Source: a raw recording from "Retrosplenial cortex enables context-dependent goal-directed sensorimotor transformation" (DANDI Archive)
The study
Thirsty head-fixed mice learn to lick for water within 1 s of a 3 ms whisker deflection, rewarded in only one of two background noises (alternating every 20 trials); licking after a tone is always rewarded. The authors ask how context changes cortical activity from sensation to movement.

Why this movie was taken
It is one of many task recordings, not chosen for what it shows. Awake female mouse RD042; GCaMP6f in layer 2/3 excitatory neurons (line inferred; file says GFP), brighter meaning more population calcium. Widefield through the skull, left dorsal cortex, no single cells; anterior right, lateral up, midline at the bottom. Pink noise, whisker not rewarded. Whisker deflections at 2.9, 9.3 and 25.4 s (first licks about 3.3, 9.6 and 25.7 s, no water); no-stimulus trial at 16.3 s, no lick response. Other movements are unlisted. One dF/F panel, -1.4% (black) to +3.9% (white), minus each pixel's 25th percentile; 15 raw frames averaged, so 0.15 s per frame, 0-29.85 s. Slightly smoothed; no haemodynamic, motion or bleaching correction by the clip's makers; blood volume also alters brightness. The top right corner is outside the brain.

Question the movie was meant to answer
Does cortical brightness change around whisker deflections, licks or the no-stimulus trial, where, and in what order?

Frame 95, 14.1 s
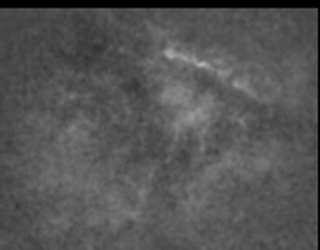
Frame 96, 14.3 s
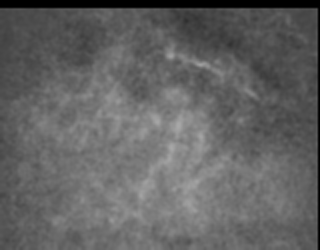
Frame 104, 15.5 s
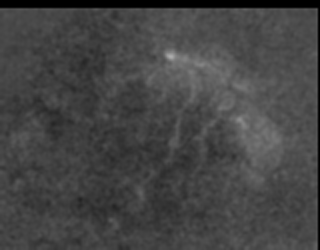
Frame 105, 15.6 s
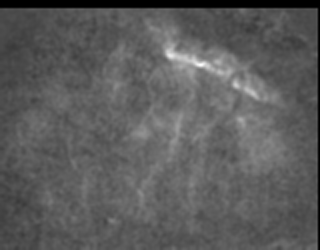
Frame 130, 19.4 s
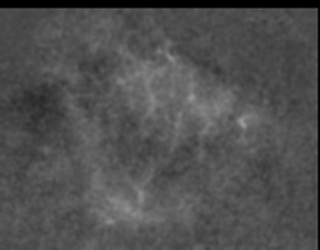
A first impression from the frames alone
One compact orofacial patch is singled out as bright, then dark, in repeated episodes. Seen: a patch of nearly constant size and place stands out bright at 13.5 to 14.1 s, is dark at 14.4 s, is a round dark spot again at 17.9 and 20.4 to 20.6 s, and is roughly where a bright patch lies at 28.9 s. The notes treat these as separate events. Inference: this may be one functional module, such as a lip, jaw or tongue representation, that is recruited and then suppressed as a unit. The reversal between 14.1 and 14.4 s looks fast for calcium clearance alone, so active suppression, small-vessel blood volume or brain motion could add. A fixed vascular or optical patch is the main alternative.

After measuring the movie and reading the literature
A mouth-area patch brightens, then quickly dims
One spot about a millimetre wide, in or near the mouth-touch area of a mouse's cortex, repeatedly stands out as bright or dark, most likely because local activity there switches on and stops; we found no evidence that it is actively suppressed as a unit.

What was not shown comes first. There is no face video, blood-volume channel or raw frame here, so neither the body part nor the cause of the dimming could be tested directly. The test of suppression that could be run came out against it: whisker-cortex jumps precede a patch dip of 0.5% in 1 of 41 cases in the four GCaMP movies, and 1 of 8 in GFP.

What is seen is a patch about a millimetre wide near the approximate tongue/jaw somatosensory position. It is bright from 13.2 to 13.95 s by about 0.5-0.8% against its surroundings and dark from 14.4 to 14.85 s by 0.3-0.46%. In 12 of 13 frames tested without spatial filtering, it differs in one direction from all eight neighbouring sectors, so filtering did not make it. Averaging 15 raw frames blurs the 0.45 s fall and could hide or alias licking rhythms; subtracting each pixel's 25th percentile sets what counts as 'below baseline' but cannot create a local reversal in time.

The reader's description needs narrowing. Bright and dark centres differ by about 0.2 mm, a second focus 0.9 mm away acts separately at 18 s, and only one of three dark episodes is clearly below baseline. One unit reversing as a whole is not supported.

Fast local drops at this site occur in 4 of 4 GCaMP movies, three mice, and 0 of 2 GFP movies, a result stable to 16 px shifts. They are not unique to it: 16-37% of map positions in GCaMP movies have such a drop. In RD042, 3 of 5 first licks give rises above the 95th percentile, including 2 of 2 in the independent movie; RD055's one lick does not. This favours local calcium activity in orofacial sensory cortex, inferred rather than shown.

The dimming needs no suppression. It takes about 0.45 s, and an equal fall occurs elsewhere in the movie. Troughs follow bright peaks little more often than expected, 16 of 36 against 13.6. Blood is a weaker account: surface vessels are bright when the patch is dark, the opposite of vascular episodes at 10.8 and 27.15 s, though GFP mice show slow troughs as deep and microvessels are unresolved. Edge-streak flashes, a motion proxy, coincide once but predict dips at base rate, 2 of 9.

The nearest opened paper is PMC8285666, which reports averaged whisker-evoked orofacial suppression. What remains new is a modest description of compact single events within orofacial cortex, not found in the source passages read.

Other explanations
Active suppression as a unit (about 7% as a real contributor). For: the 14.4 s dip follows a whisker-S1 jump at 14.25 s. Against: a local dip of 0.5% or more follows only 1 of 11 whisker-S1 jumps in this movie and 0 of 30 in the other GCaMP movies (1 of 41), while 1 of 8 GFP jumps does. Bright peaks are followed by a trough in 16 of 36 cases in GCaMP movies, against about 13.6 expected from base rates. 
Blood volume as main cause (about 10%). For: equally deep GFP troughs at the site. Against: those are slow (longest runs 8-16 frames against at most 5 here) and surface vessels are bright, not dark, in dark frames. Unresolved microvessels are not excluded.
Motion or fixed optical patch as main cause (about 8%). For: edge streak flashes in frames 95-96 (z +1.7, +1.5), just before the dip; patch and streak correlate -0.36. Against: 2 of 9 flashes are followed by a dip, equal to the 0.20 base rate; removing the streak leaves the dip (-0.41 at frame 98, -0.45 at 99); bright phase precedes the flash. This is a proxy, not a motion measurement.
Single unit with one centre: not supported; 8 px offset, two foci.

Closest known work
NEAREST: PMC8285666 (Esmaeili 2021; opened): whisker deflection is followed by a transient decrease in tjS1/tjM1 of expert mice, suppressed tjM1 firing, tdTomato control. Same: orofacial cortex dims after whisker cortex activates. Differs: stimulus-evoked average over broad areas. Left as new here: only a description of single compact orofacial patches, since the whisker-linked dip was 1 of 41.
PMC13313688 (source; opened): tjS1 in trial averages, GFP control.
PMC9974100 (Ding 2023; opened): unprompted synchronised upper-lip/jaw S1 activity in a pain model, mainly two-photon.
PMC12119086 (opened): GFP changes of about 1% from blood occlusion; supports the blood rival in general.
PMC6859494 (abstract only): tongue-jaw motor cortex in licking.
PMC5328594 (abstract only): spontaneous mesoscale motifs.

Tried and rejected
Whisker-S1 jump followed by patch dip: 1 of 41 in GCaMP, 1 of 8 in GFP. Peak-then-trough coupling: 16 of 36 against about 13.6 expected. Alternating-frame rhythm at 13.2-14.1 s: about 2.5 session SD, not claimed. Streak flash as the driver: 2 of 9, at base rate. Lick link beyond RD042: not seen in RD055 (1 lick). PB201 (GFP) falls below typical after 3 of 3 licks, PB191 reaches the 92nd percentile once, so small slow non-calcium lick changes exist. True motion estimate not possible from dF/F only.

